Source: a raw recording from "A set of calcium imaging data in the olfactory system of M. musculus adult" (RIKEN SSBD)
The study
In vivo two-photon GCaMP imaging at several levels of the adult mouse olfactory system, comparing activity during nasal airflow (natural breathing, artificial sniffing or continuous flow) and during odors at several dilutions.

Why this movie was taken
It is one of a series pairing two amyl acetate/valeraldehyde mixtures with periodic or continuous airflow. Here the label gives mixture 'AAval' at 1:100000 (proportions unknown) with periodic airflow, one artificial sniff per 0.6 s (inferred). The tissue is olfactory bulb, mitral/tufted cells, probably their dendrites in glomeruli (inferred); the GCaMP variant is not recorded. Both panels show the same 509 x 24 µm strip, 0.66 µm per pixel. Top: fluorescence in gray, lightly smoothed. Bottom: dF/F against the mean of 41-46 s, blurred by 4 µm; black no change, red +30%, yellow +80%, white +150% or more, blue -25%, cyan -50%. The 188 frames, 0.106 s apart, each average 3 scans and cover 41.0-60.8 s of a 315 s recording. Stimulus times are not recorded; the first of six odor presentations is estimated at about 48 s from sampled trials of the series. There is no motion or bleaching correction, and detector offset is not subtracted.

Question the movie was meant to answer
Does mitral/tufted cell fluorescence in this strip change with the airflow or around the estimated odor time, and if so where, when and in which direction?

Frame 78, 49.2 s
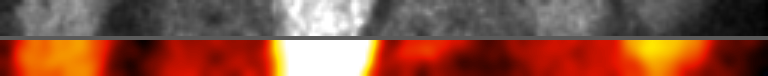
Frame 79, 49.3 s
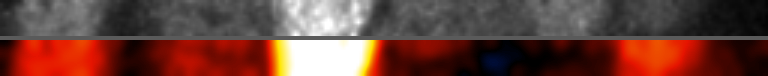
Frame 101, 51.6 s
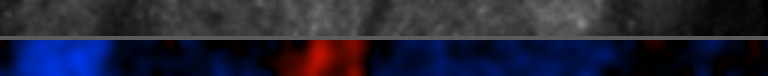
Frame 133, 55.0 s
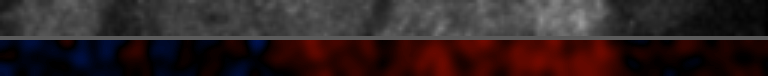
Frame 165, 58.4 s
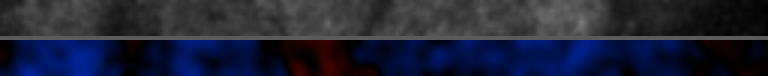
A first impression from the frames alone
After the odor burst one glomerulus falls below its usual troughs and loses its airflow rhythm, which regrows over several seconds. Seen in frames: the far patch crosses its mean near 50.1 s and sits about 15-20% below it until about 52-53 s. Its 0.6 s banding in the kymograph flattens, then returns cycle by cycle. Peaks regain the mean near 53.8 s and pass it near 56-57 s, while troughs stay deep for longer. The low region has the same borders as the odor response, and the patch that is brightest at rest keeps pulsing, so global drift or focus loss is unlikely. Inference: odor may have silenced the airflow response of the same sensory neurons (cross-adaptation of mechanical and odor transduction), and the drop below the usual troughs would then be the loss of a steady airflow-driven calcium level. Postsynaptic or presynaptic inhibition could look the same. From the earlier notes: a similar dip appears in the other periodic-airflow recording and is nearly absent under continuous airflow.

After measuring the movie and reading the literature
Odor briefly weakens one glomerulus's airflow rhythm
In both of two recordings with pulsed airflow, after two sniffs of odor one patch of the mouse olfactory bulb dropped about 30% below its usual brightness and its pulsing with the airflow nearly stopped, then regrew over about five seconds; no other glomerulus-sized patch in the strip dimmed like this, although one other odor-responding patch also pulsed more weakly in one of the two recordings.

What could not be tested comes first. Sensory terminals were not imaged, inhibition was not blocked, and each file holds one of six odor presentations. The count is two periodic-airflow events in one glomerulus; the effect is large in both. The cause is inferred.

Regular artificial sniffs make mitral/tufted fluorescence pulse at 1.67 Hz, and odor arrives on two sniffs near 48.7-49.5 s. The left-end glomerulus then falls below its usual troughs and nearly stops pulsing. The first reader was right, and the effect is deeper than described. In the main movie the mean reaches -30%, troughs -34% (pre-odor never below -20%), and the pulse a quarter of normal. The second periodic movie reaches -33%, -41% and 4%. The pulse regrows with a time constant of 3-3.6 s and the mean with 5-7 s, at unchanged phase. All four post-odor windows lie outside the whole pre-odor range in both movies.

Imaging or processing is unlikely to have produced it. Nothing moves. Averaging three scans gives about 5.6 samples per sniff and treats all patches alike. The brightest patch keeps pulsing, so airflow continued. Both panels agree. The excerpt's 41-46 s baseline sets only the zero; detector offset would change percentages, not the pattern.

The specificity is narrower than it first looked. No other glomerulus-sized patch dims comparably, though two of them respond more strongly to odor. But one of these, F, also loses part of its pulse in movie 16 (3 of 4 windows) and none in movie 14.

Loss of airflow drive is the simplest account. Indicator decay leaves calcium between sniffs, so stopping the drive should sink it to roughly the depth seen, an estimate that depends strongly on the time constant. Sensory neurons sense pressure and odor through a shared cAMP pathway (PMC7198493), so odor adaptation could blunt both.

Against this, the same glomerulus dips only 5-8% under continuous airflow (0 of 2 large dips) and stays well above its periodic minimum in decoded units, and its mean recovers later than its pulse. Inhibition in the bulb or mitral/tufted afterhyperpolarization is nearly as likely.

The nearest paper opened, PMC13066794, already reports seconds-long post-odor suppression of excited mitral/tufted glomeruli. What I did not find in print is the accompanying loss and cycle-by-cycle regrowth of the airflow rhythm. The probable source, Iwata et al. 2017, could not be opened and may show these traces.

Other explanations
1. Inhibition within the bulb (periglomerular or granule cells, GABA-B on sensory terminals) or intrinsic mitral/tufted afterhyperpolarization. For: seconds-long recovery, mean slower than pulse, dip below the continuous-flow level, only one of three strong responders dims. Against: nothing decisive; PMC8059884 found that suppressive mitral/tufted calcium responses nearly always come with reduced glutamate input, though it measured suppression during odor. About 40%, alone or combined with the best explanation.
2. The L pulse is a response to a trace odorant in the pulsed air, and this is ordinary odor self-adaptation, not cross-modal. For: L responds to this odor. No pulse under continuous flow fits either reading. Not separable here; it is a variant within the best explanation's share.
3. Ordinary indicator kinetics with no loss of drive. Pulses should then ride on the decay at full size, as E's do. Rejected.
4. Motion, focus, bleaching, averaging or display artefact. Zero drift, local borders, reversible, 2 of 2, E unchanged. Under 3%.
5. Airflow interruption after odor. E and D keep pulsing. Rejected. A weaker or altered airflow affecting only some patches is not excluded: F also weakened in movie 16.
6. Hemodynamic absorption. Sharp glomerular borders and loss of the 1.67 Hz pulse argue against; no structural channel to exclude it. About 5%.

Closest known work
Nearest: PMC13066794 (opened), mouse glomerular mitral/tufted GCaMP6f. Same: glomeruli excited by odor become suppressed after offset, lasting seconds. Different: population geometry; the passages read contain no per-cycle airflow pulse loss or regrowth. It argues that sensory adaptation alone is not enough. Left as new relative to it: in one glomerulus, 2 of 2 events, the dip comes with near loss of the airflow pulse, which regrows at fixed phase.
PMC8059884 (opened): suppressed mitral/tufted calcium usually accompanies reduced glutamate. Different: suppression during odor, not after it.
PMC7198493 (opened): states that some receptors sense odor and mechanical stimuli through a shared Gαolf/ACIII pathway; sensory neurons without OMP are silenced by repeated odor or mechanical stimulation. Different: slices, knockout, no odor-then-airflow test in the passages read.
PMC13116878 (opened): basal glomerular activity partly airflow-driven and glomerulus-specific; no brief post-odor dip in the passages read.
PMC7378796 (opened): sniff-locking in sensory and mitral/tufted cells; no post-odor loss in the passages read.
PMC6597857 (opened): artificial inhalation imaging; suppression visible only when ongoing activity is high. No post-odor rhythm loss in the passages read.
PMC4299258 (Connelly 2015): not in the open collection.

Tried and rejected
Drift and texture checks: no artefact. Phase shift as the cause of the flattened pulse: rejected. Spill from the neighboring gap: the dip survives subtraction and is uniform in both halves of L. Color-panel cross-check: L is deeper blue in the dip (183, 185) than in 90th-percentile pre-odor frames (102, 111), so it is not a gray-scale decoding error. A general after-effect of strong odor responses: rejected for the dimming, since F and C do not dim; not fully rejected for the pulse, since F weakened in movie 16 (3 of 4 windows). My earlier claim that only L loses its pulse was narrowed for this reason. Strict single-drive model (mean = k x amplitude): fits only partly, predicts -8% where pre-odor is 0%. Deconvolution to locate the no-drive floor: too tau-dependent to prove full silencing. C's early post-odor pulse rides on a decaying tail and is not measurable.

